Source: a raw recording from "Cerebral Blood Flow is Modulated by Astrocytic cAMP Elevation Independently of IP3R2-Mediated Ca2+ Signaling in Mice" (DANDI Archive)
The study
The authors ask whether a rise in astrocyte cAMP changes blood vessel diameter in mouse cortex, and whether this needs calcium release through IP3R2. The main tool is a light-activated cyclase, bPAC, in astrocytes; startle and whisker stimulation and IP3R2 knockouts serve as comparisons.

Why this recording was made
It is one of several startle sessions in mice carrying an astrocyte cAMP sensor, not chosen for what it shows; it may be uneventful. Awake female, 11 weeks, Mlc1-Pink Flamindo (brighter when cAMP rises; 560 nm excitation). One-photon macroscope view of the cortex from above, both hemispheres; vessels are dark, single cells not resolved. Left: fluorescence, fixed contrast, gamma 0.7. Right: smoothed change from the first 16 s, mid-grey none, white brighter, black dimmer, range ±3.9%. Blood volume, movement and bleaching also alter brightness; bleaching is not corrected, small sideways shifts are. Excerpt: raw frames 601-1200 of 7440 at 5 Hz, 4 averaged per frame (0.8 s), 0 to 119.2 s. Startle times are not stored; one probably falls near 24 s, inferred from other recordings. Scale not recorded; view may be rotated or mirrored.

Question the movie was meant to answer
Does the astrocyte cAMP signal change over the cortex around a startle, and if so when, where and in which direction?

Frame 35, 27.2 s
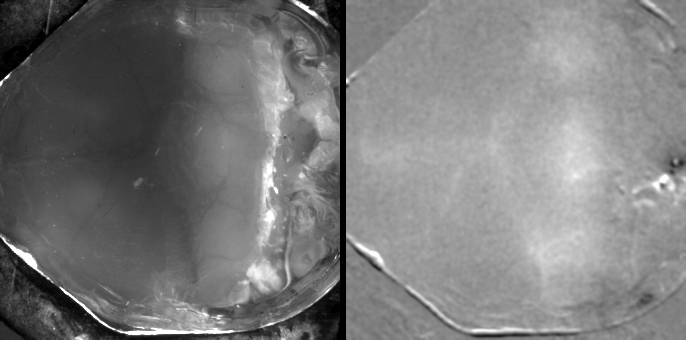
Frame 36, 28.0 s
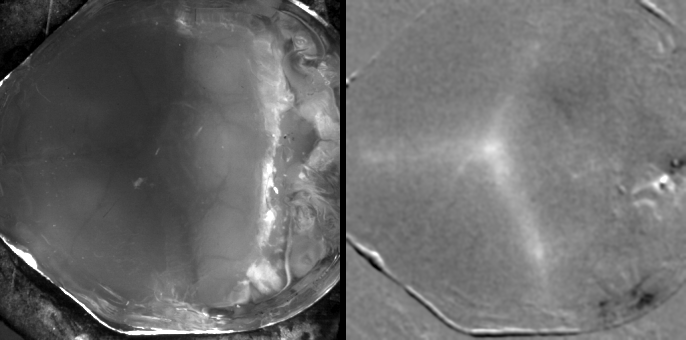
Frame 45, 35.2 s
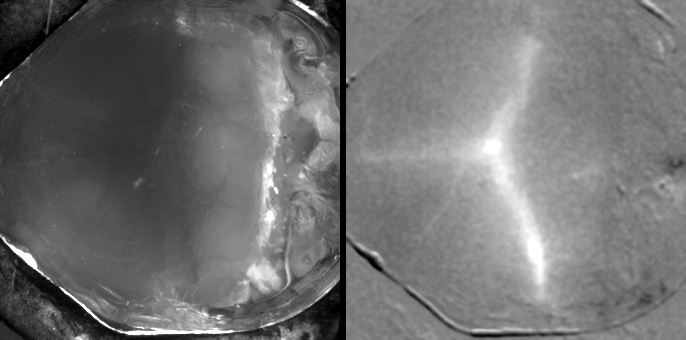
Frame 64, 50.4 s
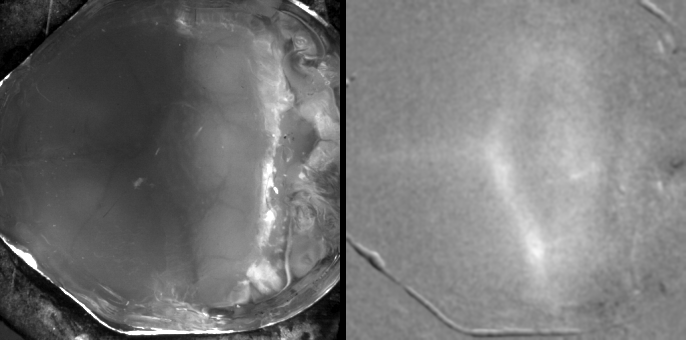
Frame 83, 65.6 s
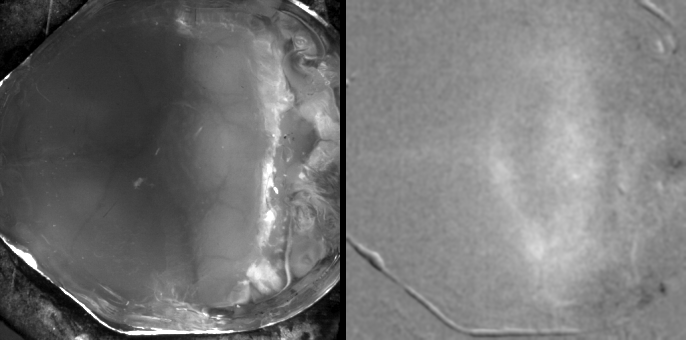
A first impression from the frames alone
A slow venous wave follows the movement-locked flash and looks different in space. After the fast flash (23.2-26.4 s) collapses, the sinuses brighten again over about 8 s to a peak near 37 s, then fade over tens of seconds while the window rim changes little. The fast phase is wide and haloed. The slow phase is narrow, sharply follows the vessel courses and favours the diverging branches over the sagittal sinus. Different shapes suggest different mechanisms. The fast phase is probably mechanical squeezing. The slow phase could be more oxygenated venous blood after increased flow (deoxyhaemoglobin absorbs more of the red emission), active narrowing of the sinus wall under sympathetic drive, or gradual drainage. Active dural sinus tone after a startle would be the most novel reading, but it is speculative.

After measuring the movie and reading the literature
Startled mouse brain: veins brighten again after flash
In four of five startled mice whose large brain veins were in view, these veins flashed bright and then clearly brightened again over about 5-10 seconds; more oxygen-rich venous blood is the likeliest cause, but that was not tested.

What causes the second brightening is untested: one wavelength cannot tell oxygen from blood volume, and no negative control was available. What is seen is firm. In 4 of 5 mice with the large dural sinuses in view, these flash bright at the startle and brighten again over the next 5-10 seconds; the fifth is obscured by movement. In the main recording the lower branch falls to 0.31% above its flank at 27 s, climbs to 2.22% at 36 s and halves by 50 s, against baseline scatter of 0.14%. The branches are favoured over the sagittal sinus in the slow phase (ratio 2.6, against 0.9 in the flash).

Two details alter the first reader's reading. The flash is wide mainly because the whole cortex brightens with it; the local width is kept in 3 of 4 segments and narrower in 1 of 4. And the slow phase is not restricted to sinuses. Thin surface vessels running to them dip at 28-30 s in 9 of 9 boxes from three mice, then brighten. The brightening is circular, since boxes were picked by it; the dip and timing are not. The tissue around also rises modestly.

A venous tree that darkens and then brightens suits arousal hyperaemia, in which flow outruns oxygen use and venous blood loses deoxyhaemoglobin. I put this at about 60%. Several measurements speak against it. Sinuses peak before their tributaries in 3 of 4 movies, the reverse of washout. One mouse shows the slow phase without tissue darkening (210). The same-vessel darken-then-brighten correlation holds in one cortical box (-0.49) and not in the other (0.04). Sinus narrowing (about 22%) explains the order but not the tributaries. Sharpness falls about 3% at the slow peak, so a small focus effect remains possible. Small flashes at 17.6 and 79.2 s brought no slow wave and a slight shoulder.

Could processing make it? Averaging four frames (0.8 s) cannot create a rise lasting 8 s, and it appears in the unsubtracted left panel. There is no depth projection. Right-panel clipping at 3.9% affects the flash, so widths came from the left panel. Percentages depend on a 16 s baseline containing small flashes and on an unknown camera offset, so absolute sizes are uncertain. The excerpt holds one main startle per mouse, from a longer session.

The source paper was not readable; the record is silent on the slow phase. The nearest paper opened, PMC11931294, reports early venous blood loss at locomotion onset. New is only the second, slow sinus brightening after startle, of a known haemodynamic kind.

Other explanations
1. Sustained narrowing or compression of the sinuses, active or from intracranial pressure (about 22%, alone or as main contributor). For: branch preference; sinus peaks earlier in 3 of 4 movies; 1 of 4 segments narrower; dural vessels reported to constrict with locomotion (PMC4181491 abstract). Against: thin tributaries brighten too; 3 of 4 segments keep width. My earlier statement that sinus tails are longer does not hold: time to 25% overlaps (main 54-70 vs 50-68 s; 209 45-62 vs 49-67; 216 branches 52-54 vs 48-70, sagittal 115).
2. Slow movement, focus or posture (about 8%): shift is tiny, but sharpness falls about 3% in the slow phase.
3. Astrocyte cAMP as cause of the vessel-shaped part (about 5%): sinuses hold no astrocytes. A diffuse band to the right persists to 60-90 s and was not tested; it could be cAMP, blood or bleaching. Air puffs rarely raised astrocyte cAMP in PMC6981284.
4. Passive drainage or refilling after compression (about 5%): this should go monotonically to baseline, whereas the signal falls and rises again.
Movement as trigger: of two small main-movie flashes, 17.6 s had no slow rise and 79.2 s left only a small shoulder (about 0.5% to 86 s against 0.3-0.4% before); later jolts in 209 and 216 were followed by slow rises.

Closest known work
Nearest opened: PMC11931294 (in part). Same: in awake mice, movement onset brings an early fall of haemoglobin in veins draining to the sagittal sinus and in meningeal veins; it matches our flash. Differs: locomotion, small window, later haemoglobin rises above baseline in draining veins and stays below in meningeal veins. Left as new: a distinct second brightening over sagittal sinus, junction and both branches after a startle; not found in the passages read.
PMC6893036 (in part): locomotion raises cortical oxygenation (HbO-HbR); not startle, not sinuses in the passages read. 
PMC12119086 (in part): blood changes alter GFP brightness, sagittal sinus suspected contributor; two-photon. 
PMC6981284 (in part): Pink Flamindo and air puffs. 
PMC4181491: abstract only, dural constriction in locomotion. PMC4764666: could not be opened.

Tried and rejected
Automatic picking of thin veins took in window rim and sinus in the main movie; replaced by hand-placed boxes. The fast-slow map correlation of 0.86 came from a box touching the moving rim; tighter boxes gave 0.33 and 0.23. The claim of longer sinus tails was dropped on rechecking a check. The claim that slow brightening is confined to vessels was dropped (flank and parenchyma also rise). Not run, for lack of calls: widths in other movies, selection of tributaries from an independent event, a timed look at 073. Raw 5 Hz frames were not available.

